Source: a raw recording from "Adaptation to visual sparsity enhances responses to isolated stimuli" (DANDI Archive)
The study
The authors image genetically targeted neurons of the motion-vision pathways in the optic lobe of living, head-fixed Drosophila shown light and dark patterns. They ask how these neurons adapt to stimulus sparsity, that is, whether contrast changes are rare and isolated or dense.

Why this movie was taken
It is one of many recordings made to compare cell types of the ON (brightening) and OFF (darkening) pathways; nobody chose it for what it shows. Mi1 neurons, ON-pathway medulla cells, express the calcium sensor GCaMP6f (R19F01 driver; brighter when calcium rises) in a 2-7-day-old female. The optic lobe is built of repeating columns, neighbours serving neighbouring points of the visual field. Top: fluorescence. Bottom: change from each pixel's median in this clip (grey none, white brighter, black dimmer). One plane; one minute starting 9.0 min into a 15 min recording; four raw frames averaged, about 0.31 s per frame at the stated 13 frames/s (the file also carries a conflicting rate of 3). Stimuli and their times are not recorded, nor are scale and orientation. Background subtracted and smoothed; bleaching and motion not corrected by us. Speckle is photon noise; paired black and white edges may be tissue motion; faint stripes may be stray stimulus light.

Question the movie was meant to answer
Does calcium in Mi1 neurons change during visual stimulation, and if so where, when and in which direction?

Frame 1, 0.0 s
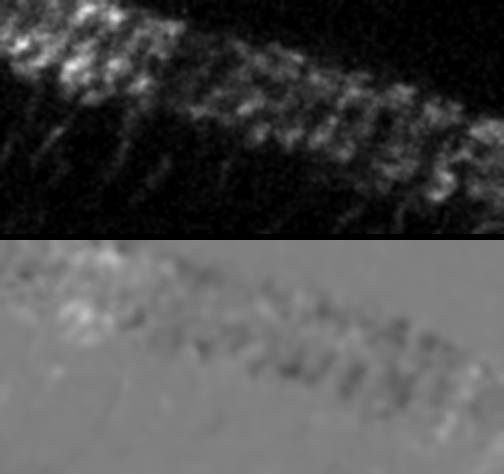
Mi1 neurons relay local brightening through the ON pathway, with one cell in each medulla column. Work elsewhere indicates that photoreceptors drive the lamina neuron L1, whose glutamate release falls when light increases. Relief from glutamate-gated inhibition, with GABAergic inhibition also needed somewhere in the circuit (PMC6845231), lets Mi1 depolarise. Calcium then enters its arbors, and it excites the direction-selective T4 cells with acetylcholine (PMC7655108). Each Mi1 carries dendrites in layers M1 and M5 and sends its axon to M9/10 (PMC5991427).

Here the GCaMP6f-filled arbors form a band of repeating clumps, roughly two tiers deep in places, and slender neurites leave one side only. That suits M9/10, where the axon ends, but without orientation the layer remains a guess. The recording probes whether these columns respond to contrast, and how sparse or dense contrast changes alter that response.

At this moment calcium is uneven along the array. Several neighbouring columns near one end sit above their clip median, as do a few at the opposite end, while many between sit below it, some as column-like stripes. This would fit different points of visual space receiving different light histories, but a single frame cannot separate that from slow drift or tissue shift. The strong resting brightness at one end may reflect expression, focus or activity.

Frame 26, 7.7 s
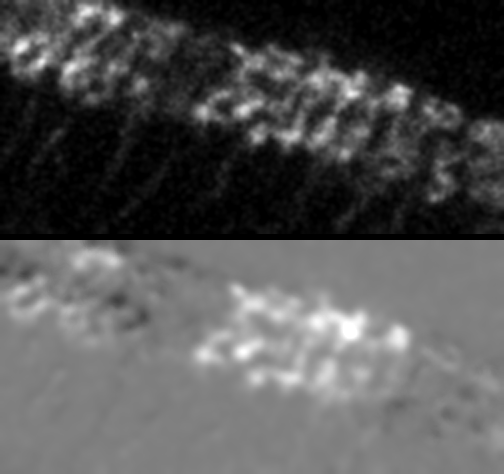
A block of neighbouring Mi1 cells in the middle of the array takes up calcium, the strongest response so far. At 7.1 s most of these arbors sat about a quarter below their median. Columns in the block's far half load first, at 7.4 s, and by 7.7 s GCaMP6f is roughly 55-100% above median through both tiers, including the columns nearest the bright end. This stagger of about 0.3 s could mean a bright edge crossing visual space or neighbouring patches lit in turn. A small tissue shift at 7.7 s explains the paired edges at the bright end, but it is too small to produce the middle rise.

The response ends abruptly along the array: the dim columns beside the bright end and those at the far end stay near median. Because the map is retinotopic, a brightening that covered only part of visual space, relieving L1's inhibition there, is the likely cause, though stimulus timing is unknown. The dim middle columns at 0.0 s now look like Mi1 cells between responses.

The bright end also responds. At 3.4 s its columns nearest the middle rose by over 40% for about one averaged frame, while the middle rose more weakly. Its steady brightness is therefore not all fixed expression.

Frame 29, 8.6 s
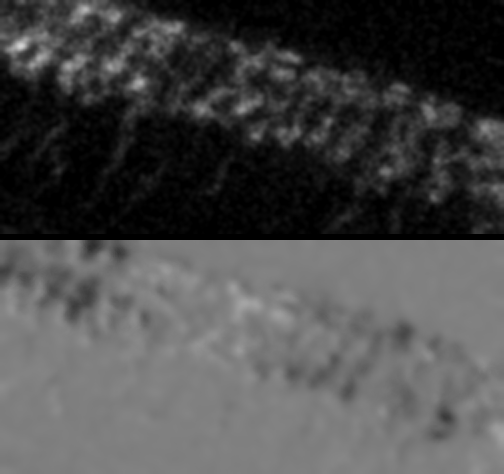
The middle Mi1 cells now lose their calcium load, most of it within the first 0.3 s. Both tiers fall together, and by 8.3 s most clumps are back near their median. Calcium entry must have largely stopped, leaving pumps and buffers to clear what remains. If the 13 frames/s rate is right, GCaMP6f's own decay probably accounts for part of the fall, so calcium itself may have dropped sooner.

Recovery is uneven along the array: columns nearer the steadily bright end, which loaded last, stay slightly elevated, while those on the far side, which loaded first, dip below median by 8.6 s. First in, first out fits a stimulus reaching the two sides at slightly different times. Darkening at those points could produce the dip, since L1 would release more glutamate and inhibit Mi1. A transient Mi1 response that ends under continued light is equally possible, and the dip may simply be resting calcium, because the median includes active periods. The bright end dips too: its columns facing the middle fall by about a third at 8.0 s and recover by 8.3 s. Its wider darkening at 8.6 s coincides with sideways tissue movement and is less secure.

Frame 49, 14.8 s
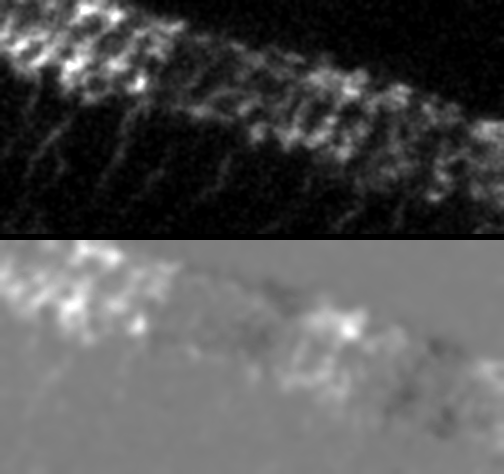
Mi1 cells at the bright end now take up calcium together, while a second group in the middle, toward the far end, does the same. The columns between them stay near or slightly below their median, so two separate stretches of the map are active at once. The bright end was 10-20% below median at 14.5 s, so its rise of about half takes one averaged frame. The second group starts from deeper, about a quarter to a third below median at 14.2-14.5 s. A dark spell there, with L1 inhibiting Mi1, may have preceded the brightening. The extreme far end had already risen at 14.5 s. The rises follow the arbors and, in similar proportion, the thin neurites beneath the bright end, which argues against stray light.

Earlier, other sets took turns: a middle-to-far block in both tiers at 11.7 s, largely gone by 12.3 s, after which a narrow strip crossing both tiers near the far end was raised until 12.6 s. That strip may be a single column or a few. These shifting sets fit a patterned stimulus brightening different points in turn, though its timing is unknown.

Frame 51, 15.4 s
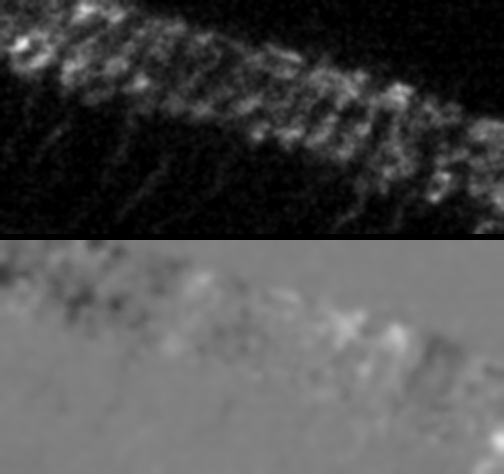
Mi1 cells at the bright end unload their calcium while the middle-to-far group is still taking it up, so the two stretches of the map run on different schedules. At 15.1 s the bright end has lost about half its rise, whereas the second group has spread to neighbours on both sides and peaks in both tiers. One shared rise and fall, such as a change in laser power or a focus shift across the whole plane, could not do this; local light histories differing by a few tenths of a second probably could.

By 15.4 s both groups have fallen. The bright end is patchily below median, from either renewed L1 inhibition or a return to rest, while the second group keeps a residue mainly in the tier away from the neurites. That may reflect its later peak or larger response there. Meanwhile a small cluster at the extreme far end gains calcium, faintly at 15.1 s and clearly now, perhaps the next patch of visual space to brighten.

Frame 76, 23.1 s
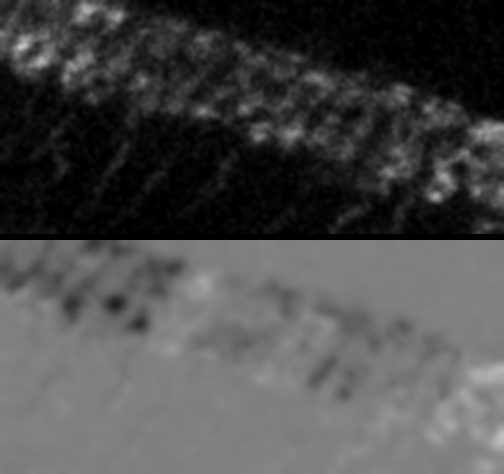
Mi1 cells at the bright end swing far below their usual calcium level as well as above it. Their arbors begin to dim at 15.4-15.7 s, and by 17.2 s the outer ones have lost about 65% of their median GCaMP6f signal, leaving this end dimmer than much of the middle. The arbors keep their shapes and adjoining columns stay near or slightly above median, so neither a focus shift nor a laser change explains the loss. The neurites beneath the outer arbors lose a similar fraction. Most of this end's resting brightness is therefore tonic calcium rather than expression. Driving L1 lowers Mi1 calcium in isolated brains (PMC6079023), so darkening that raises L1's glutamate release is the probable cause here.

Recovery is uneven. Columns facing the middle regain median by 17.5 s, the outer ones only partly, and both dip again at 18.5 s. The end is then mostly above median from 19.7 to 21.8 s and 30-40% below it by 23.1 s.

The rest of the map moves separately. The middle gains at 17.5-18.2 s, then drains to about half its median by 22.8 s, and the extreme far end takes up calcium at 23.1 s. This is consistent with a pattern lighting different points in turn. I do not read the opposed dark and bright edges at 19.1 s as responses; the tissue probably shifted.

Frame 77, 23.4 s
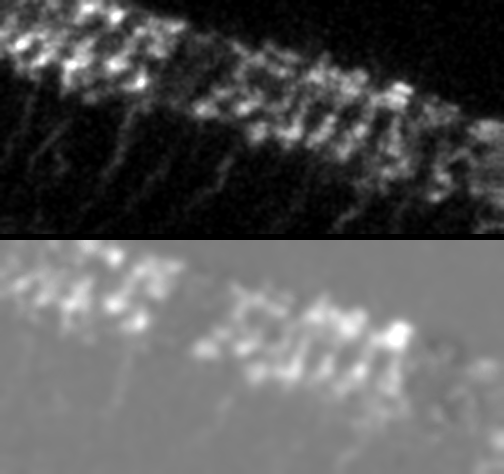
Mi1 cells in two separate stretches of the map take up calcium almost at once. The bright end reverses from below median to well above it in one averaged frame, about 0.3 s at the stated rate, and a long run of columns from the middle toward the far end rises in both tiers to about 50-80% above median. Both stretches had just been depleted, the middle run to about half its median at 22.8 s. The clumps that were most depleted at 23.1 s are now among the strongest at the bright end, so the same arbors swing both ways. Release from L1 inhibition, opening calcium entry, probably drives this, and a darker spell just before may have enlarged the step.

A few columns between the groups stay near median, having lost a slight elevation, while the far end gives up part of its earlier rise. A plane-wide focus or laser change could not produce this; a pattern switching several patches of visual space together could. The neurites beneath both stretches gain in similar proportion to their arbors, suggesting that calcium also rises along the connecting processes.

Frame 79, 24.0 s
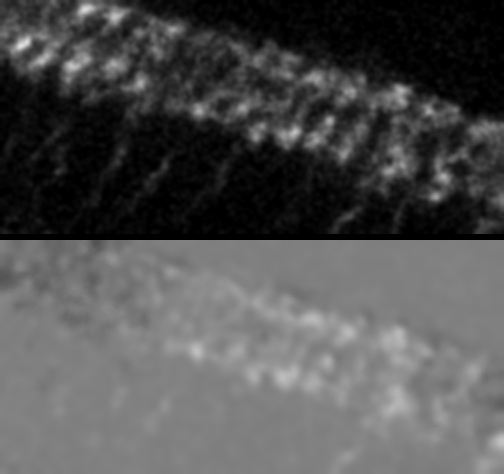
Mi1 cells at the bright end clear their calcium sooner than the middle-to-far group, although both stretches rose together at 23.4 s. At 23.7 s the bright-end columns nearest the quiet gap stay well above median while the outermost have largely lost their rise, though paired edges there reflect a small tissue shift. By 24.0 s the whole bright end is patchily at or below median. The middle-to-far arbors have also dropped, but both tiers keep a moderate residue of about a quarter above median. Light probably dimmed earlier over the bright end's visual field, with L1 restoring inhibition; different response sizes or clearance could contribute.

The gap columns, quiet during the peak, are now about 30% above median, as more modestly are some far-end arbors, hinting that neighbouring points have begun to brighten.

The neurites follow the arbors above them, losing their gain quickly beneath the bright end and more slowly toward the far end. That supports real calcium in these processes, although some slip in and out of the plane.

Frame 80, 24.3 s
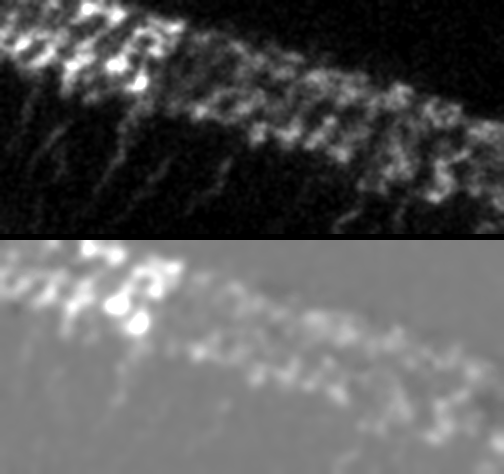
Mi1 cells at the bright end take up calcium again, only about 0.9 s after their 23.4 s response. Both tiers go from patchily at or below median to far above it within one averaged frame, so clearing the earlier load left these cells ready to be driven again. The likely cause is another brightening over their visual field that lifts L1's inhibition, though a rebound after darkening is possible.

The rise is greatest in the columns bordering the quiet gap, which nearly double their median signal, and drops off sharply there. The middle-to-far arbors barely join in: they hold the residue of their earlier load with only a small added gain, while clumps toward the far end gain somewhat more. The two stretches that rose together at 23.4 s are therefore not locked to each other, which fits separately lit patches of visual space.

The gap columns have crept up further, to about 40% above median, which fits the brightening I suspected there but is far smaller than their neighbours' response. The neurite beneath the strongest arbors gains by about three-quarters, close to the arbors' own proportion, so calcium probably rises along it as well.

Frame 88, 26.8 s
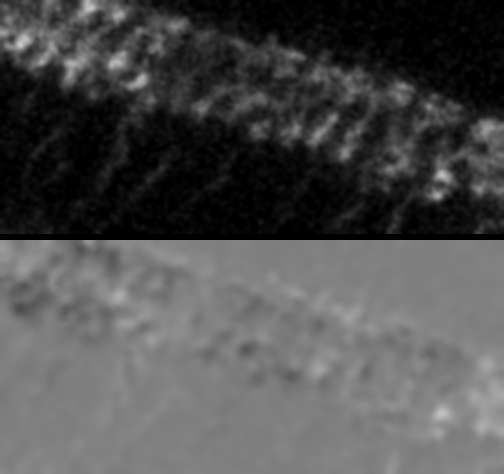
Mi1 cells at the bright end hold a partial calcium load for nearly two seconds before releasing it, unlike their 23.4 s response, which had gone by 24.0 s. The columns beside the gap fall from nearly double their median to about 65% above it by 24.6 s and 40% by 25.2 s, then edge back to about 50% and stay there through 26.2 s. Nearly all of this goes between 26.2 and 26.8 s. Since these arbors cleared faster before, slow indicator decay cannot easily explain the plateau. Calcium entry probably continued at a lower level, under maintained or repeated brightening, until L1 inhibition returned.

The middle-to-far group drains separately, reaching about median by 25.5 s. Far-end arbors instead gain calcium by 25.2 s, and the outermost of them remain elevated at 26.8 s, consistent with brightening at another visual location.

The neurite under the strongest arbors stays over 50% above its median at 25.5-25.8 s and fades with them, favouring real neurite calcium. From about 26.8 s the outlines of arbors and neurites begin to change along the whole array. The imaged plane is moving, so the dark, ring-like outer clumps now are not safely a calcium loss.

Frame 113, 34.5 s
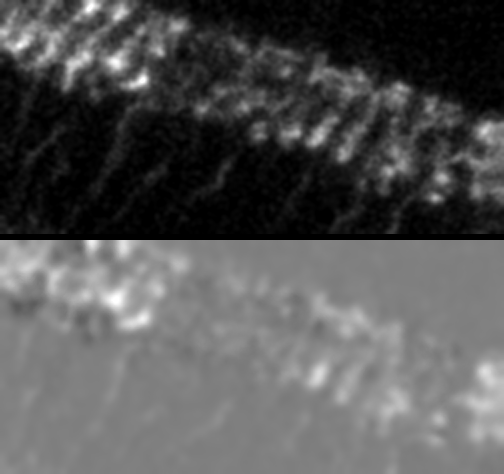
Mi1 cells in the middle-to-far run and at the extreme far end take up calcium, while the columns beside the bright end stay near median, again a patchwork as expected if separate patches of visual space had brightened. The extreme end goes from about a quarter above median at 33.2 s to over 60% at 34.2 s, and the middle-to-far run gains about a third at 34.5 s.

The bright end is harder to read because the imaged plane has shifted. Since about 27 s the outlines of arbors and neurites have differed along the whole array, and the columns bordering the gap have sat about a third above their clip median, more crescent-shaped than before. This offset need not be calcium, and their level at 34.5 s is scarcely above it. Changes within this plane are safer: these columns rise further at 29.5 and 33.5 s and fall to about median at 31.1 s, so they probably still respond in brief turns.

Smaller sets also took turns. A few middle columns rose in both tiers at 27.7-28.0 s and had largely recovered by 29.2 s. At 32.0 s one compact clump, perhaps a single cell's arbor, stood out; it was slightly below median by 33.2 s, when far-end arbors were raised instead. Such small sets fit local release from L1 inhibition, with quick calcium clearance afterwards.

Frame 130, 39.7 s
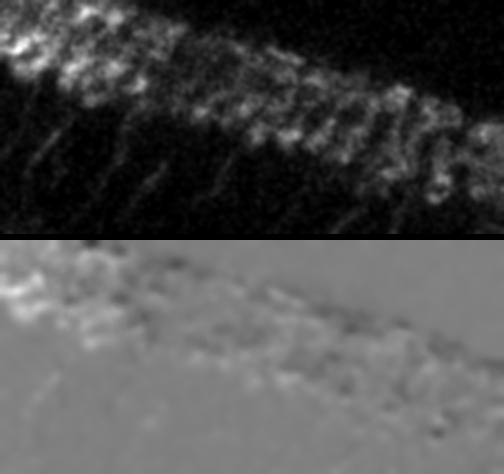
Mi1 cells near the far end carry a calcium load that outlasts their neighbours'. A cluster just inside the far end reaches about 60% above median by 35.4 s and is joined by the extreme end at 36.0-36.3 s. Both remain raised at 37.8 s, most in the tier nearer the neurites. By 38.8 s the cluster keeps only a residue and the extreme end has dipped below median. Maintained or repeated brightening, followed by renewed L1 inhibition, could explain this. The imaged plane is moving back toward its earlier position from about 36.9 s, so the slow decline may not be wholly calcium.

Other cells respond briefly. Within the shifted plane the bright end dips to about or below median at 34.8-35.7 s. Its columns beside the gap then jump to about 60% above median at 36.0 s and lose most of that by 36.9 s, too fast a swing for the slower plane shift. The middle cells next to the still-quiet gap rise in both tiers at 36.6-36.9 s and are near median by 37.5 s. The middle dips by about a fifth at 38.5 s as the bright end gains moderately.

At 39.7 s most of the array is near median. The dark rim opposite the neurites and paler rim beside them reflect a lateral tissue shift rather than calcium.

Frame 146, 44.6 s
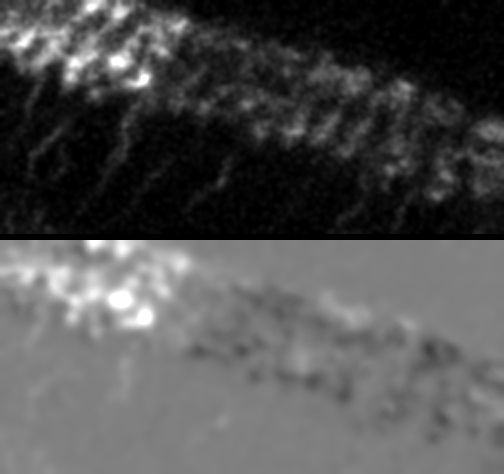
Mi1 cells at the bright end take up a large calcium load while much of the array from the middle to the far end sits below median. The columns bordering the gap swing furthest: they are about a third below median at 43.4 s, briefly near it at 43.7 s and below it again at 44.3 s. They are then about 70% above it in both tiers one averaged frame later. This again fits release from strong L1 inhibition. The outermost cells differ, staying at or above median even as those neighbours dip, so calcium varies within the bright end itself, probably with local light history.

Other groups took earlier turns. A far-end cluster rose at 40.3 s, and the middle-to-far columns gained at 40.9 s, fell back, and gained again at 42.2-42.5 s. From 43.4 s those columns sank below median as column-like stripes, reaching about a third below by 44.3 s, perhaps after local darkening.

The pale rim opposite the neurites and dark rim beside them at 44.6 s reflect a tissue shift, reversed from 39.7 s. The middle cells were already as dim at 44.3 s, before that shift, so their depletion is mainly real. The bright-end rise is too large and widespread to be movement alone.

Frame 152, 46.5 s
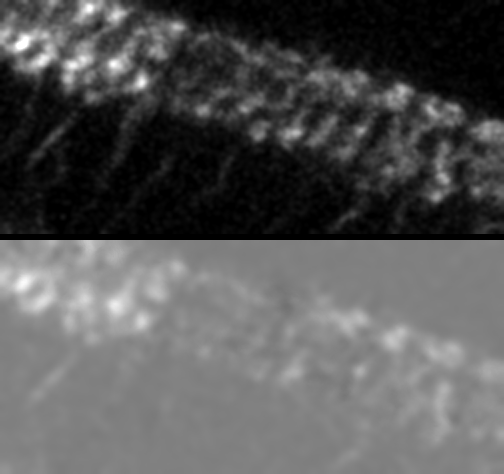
Mi1 cells at the bright end take up calcium twice in quick succession. They hold most of the 44.6 s load through 45.2 s, lose most of it by 45.5 s without falling below median, then refill strongly at 45.8 s. The same arbors beside the gap lead both responses, so these cells can be driven again almost at once. The dip spares the rest of the array, arguing against a plane-wide focus or laser change. A brief darkening, letting L1 inhibit Mi1 before light returned, could explain it. The second load then drains gradually through 46.5 s, perhaps under weakening drive.

The usually quiet gap cells join only the second response, rising from near median to over 60% above it at 45.8 s and mostly draining by 46.5 s. The second brightening probably reached a little further across visual space.

The middle columns refill to about median by 45.2 s, as expected if their darkening had ended. A small set just past the gap rises at 45.2 s and fades by 45.5 s. From 46.2 s middle-to-far and far-end cells gain moderately, most clearly in the tier away from the neurites, with one column-like strip crossing toward the other tier, consistent with brightening at those points.

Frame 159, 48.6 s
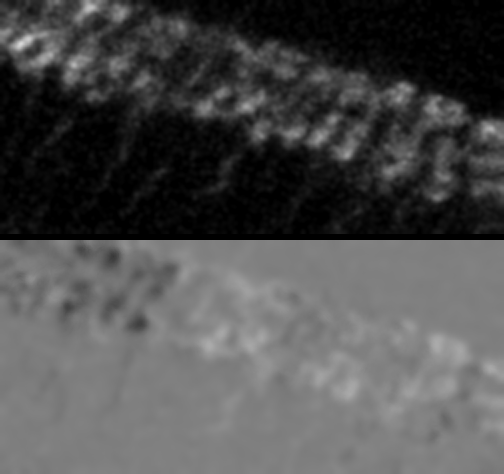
Mi1 cells at the bright end end a long spell of raised calcium and drop below their median, but not all together. The arbors beside the gap refill somewhat at 46.8 s, so the drain I described at 46.5 s was not the end of the drive. They then hold about 30% above median to 47.7 s and are only slightly raised by 48.0 s, while the outermost cells hold or regain a moderate load. Those clear mostly by 48.3 s, and at 48.6 s both are below median, most deeply in a few gap-side clumps. Darkening, with L1 inhibition returning earlier on the gap side, is the probable cause.

The gap cells respond in their own right, reaching about 60% above median at 47.7 s and draining to near it by 48.6 s. The middle-to-far cells run on another schedule: raised at 46.8 s, about a fifth to a quarter below median at 47.4-47.7 s, up again in both tiers by 48.0 s, strongest toward the far end at 48.3 s, then partly cleared. Cells just past the gap gain modestly as the bright end falls. These opposite changes argue against a plane-wide artefact, though striping at the extreme far end suggests brief movement there.

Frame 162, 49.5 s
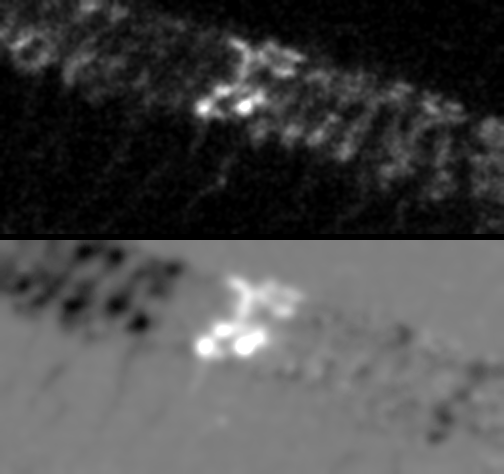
One or a few Mi1 cells just past the gap take up a large calcium load while neighbours on both sides stay out, the most isolated strong response so far. Their slight gain at 48.6 s had mostly faded by 48.9 s; then GCaMP6f jumps at 49.2 s and climbs further at 49.5 s, so calcium entry probably continued beyond the first step. A small brightening in visual space, lifting L1's inhibition there, is the likely cause.

A slender process linking the tiers brightens with the clumps, suggesting that both tiers belong to the same cells and respond as one unit. A faint gain in a neurite leaving the near clump adds modest support for real neurite calcium.

The bright end meanwhile sinks steadily, now including the outermost cells, and is far below median in both tiers. This probably reflects sustained L1 inhibition under darkening, removing tonic calcium. The middle-to-far cells settle near median, with a small depleted set near the far end.

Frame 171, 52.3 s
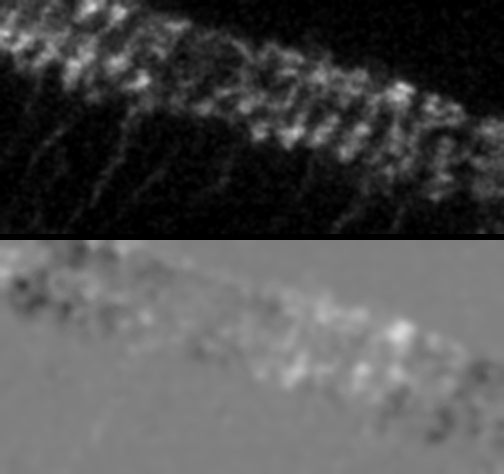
Mi1 cells at the bright end refill to about their median after roughly three seconds of depletion, while the isolated cells past the gap unload. Those isolated cells are still strongly loaded at 49.8 s but keep only a residue by 50.5 s, in line with a brief local drive followed by rapid clearance.

The bright-end depletion eases at 50.5 s, deepens again by 51.1 s, and lifts substantially only between 51.7 and 52.3 s. L1 inhibition probably relaxed briefly, returned, and then ended; the interruption argues against slow drift. Refilling stops near median rather than overshooting, perhaps because light returned only to an intermediate level. The neurites beneath these arbors were also below median and recover with them, which modestly supports neurite calcium, though focus could contribute.

Elsewhere, gap cells and some far-end cells gain moderately at 51.7 s. By 52.3 s the gap has settled, middle-to-far cells are raised in both tiers, and the extreme far end has dipped, consistent with changing local light.

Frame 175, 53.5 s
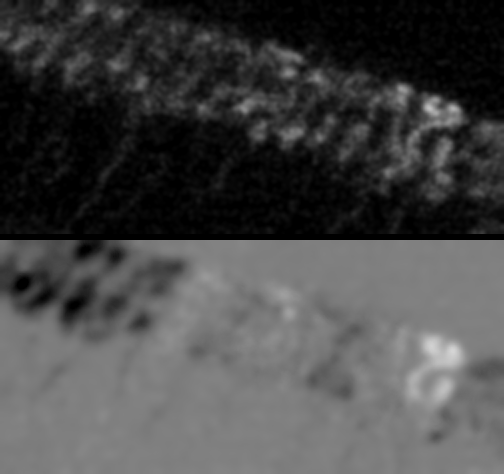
Mi1 cells at the bright end lose calcium again while a compact far-end group loads, so neighbouring parts of the map move in opposite directions. The bright end's return toward median was short-lived: its arbors hold there through 52.6 s and begin to slip at 52.9 s, then dim clearly in both tiers at 53.2 s and further, to about half their median, at 53.5 s. The depletion stops sharply at the gap, where cells are near or slightly above median at 53.5 s, so renewed L1 inhibition after local darkening is the probable cause. The neurites beneath dim in proportion, again favouring real neurite calcium.

The middle-to-far cells peak at 52.6 s. By 52.9 s their load persists mainly at the gap side and in one far clump, and by 53.2 s the middle has mostly cleared. The far-end group, slightly below median through 52.9 s, jumps to about 50% above it at 53.2 s and stays loaded at 53.5 s as its nearer neighbour clears. A curved process joining its tiers brightens with them, suggesting the same few cells. This sequence could reflect a moving brightening or separate patches lit in turn.

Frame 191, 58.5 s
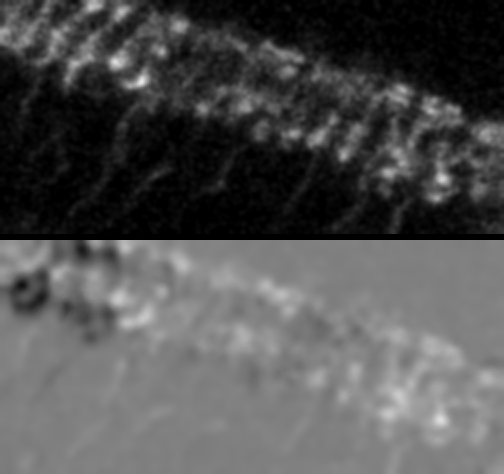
Mi1 cells at the bright end refill partly after about five seconds of mostly depleted calcium, most visibly beside the gap. At 54.2 s the outer arbors keep little more than a quarter of their median signal, with shapes unchanged, so the loss is calcium. They ease at 54.8 s, deepen at 55.4 s, recover to about a third below median at 56.0 s and sink again by 57.2 s. L1 inhibition probably came and went in step with local darkening.

The imaged plane moves again from about 56.6 s, with arbor outlines and neurites changing along the whole array by 57.8 s. The second trough therefore cannot be matched closely to the first, and the bright crescents beside the gap partly reflect the new plane. Within that plane, between 57.8 and 58.5 s, outer and gap-side arbors both gain by about 30% of their median signal, so some refilling is real.

The rest of the map is driven separately: the far-end group clears by 54.5 s as a middle set loads in both tiers, itself gone by 55.1 s. Column-like middle-to-far strips rise at 56.0 s, then far-end cells from 56.6 s, consistent with changing local light. The widespread modest gains at 58.5 s may owe much to the plane shift.

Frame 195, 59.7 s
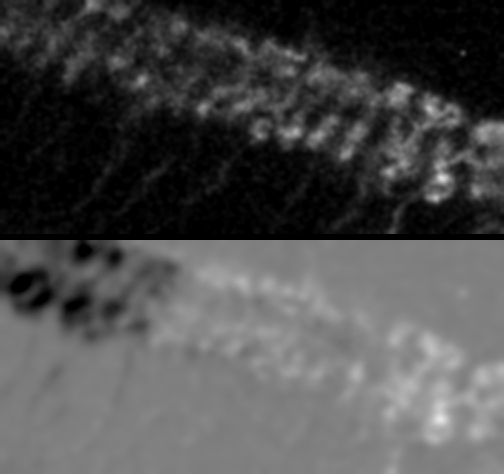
Mi1 cells at the bright end release the calcium they had just regained. The arbors beside the gap stay about 15% above median through 59.1 s, fall below it by 59.4 s, and are about 40% below it in both tiers at 59.7 s. The outer arbors give up their partial refill a little sooner, from 58.8 s, and end about 65% below. The plane held nearly steady between 58.5 and 59.4 s, so this fall is real, although dark cores that persist among the outer clumps may partly reflect the shifted plane. Renewed L1 inhibition after local darkening probably ended a brightening there lasting about a second. The neurites beneath dim too, supporting real neurite calcium.

The far-end cells instead hold or increase their load in both tiers, and extreme far-end arbors join from 59.1 s, suggesting maintained or repeated brightening there. The gap and middle cells are only modestly raised, and the shifted plane may account for that. These opposing changes across a sharp border rule out a plane-wide brightness change as the sole cause, leaving local visual drive the likeliest explanation.

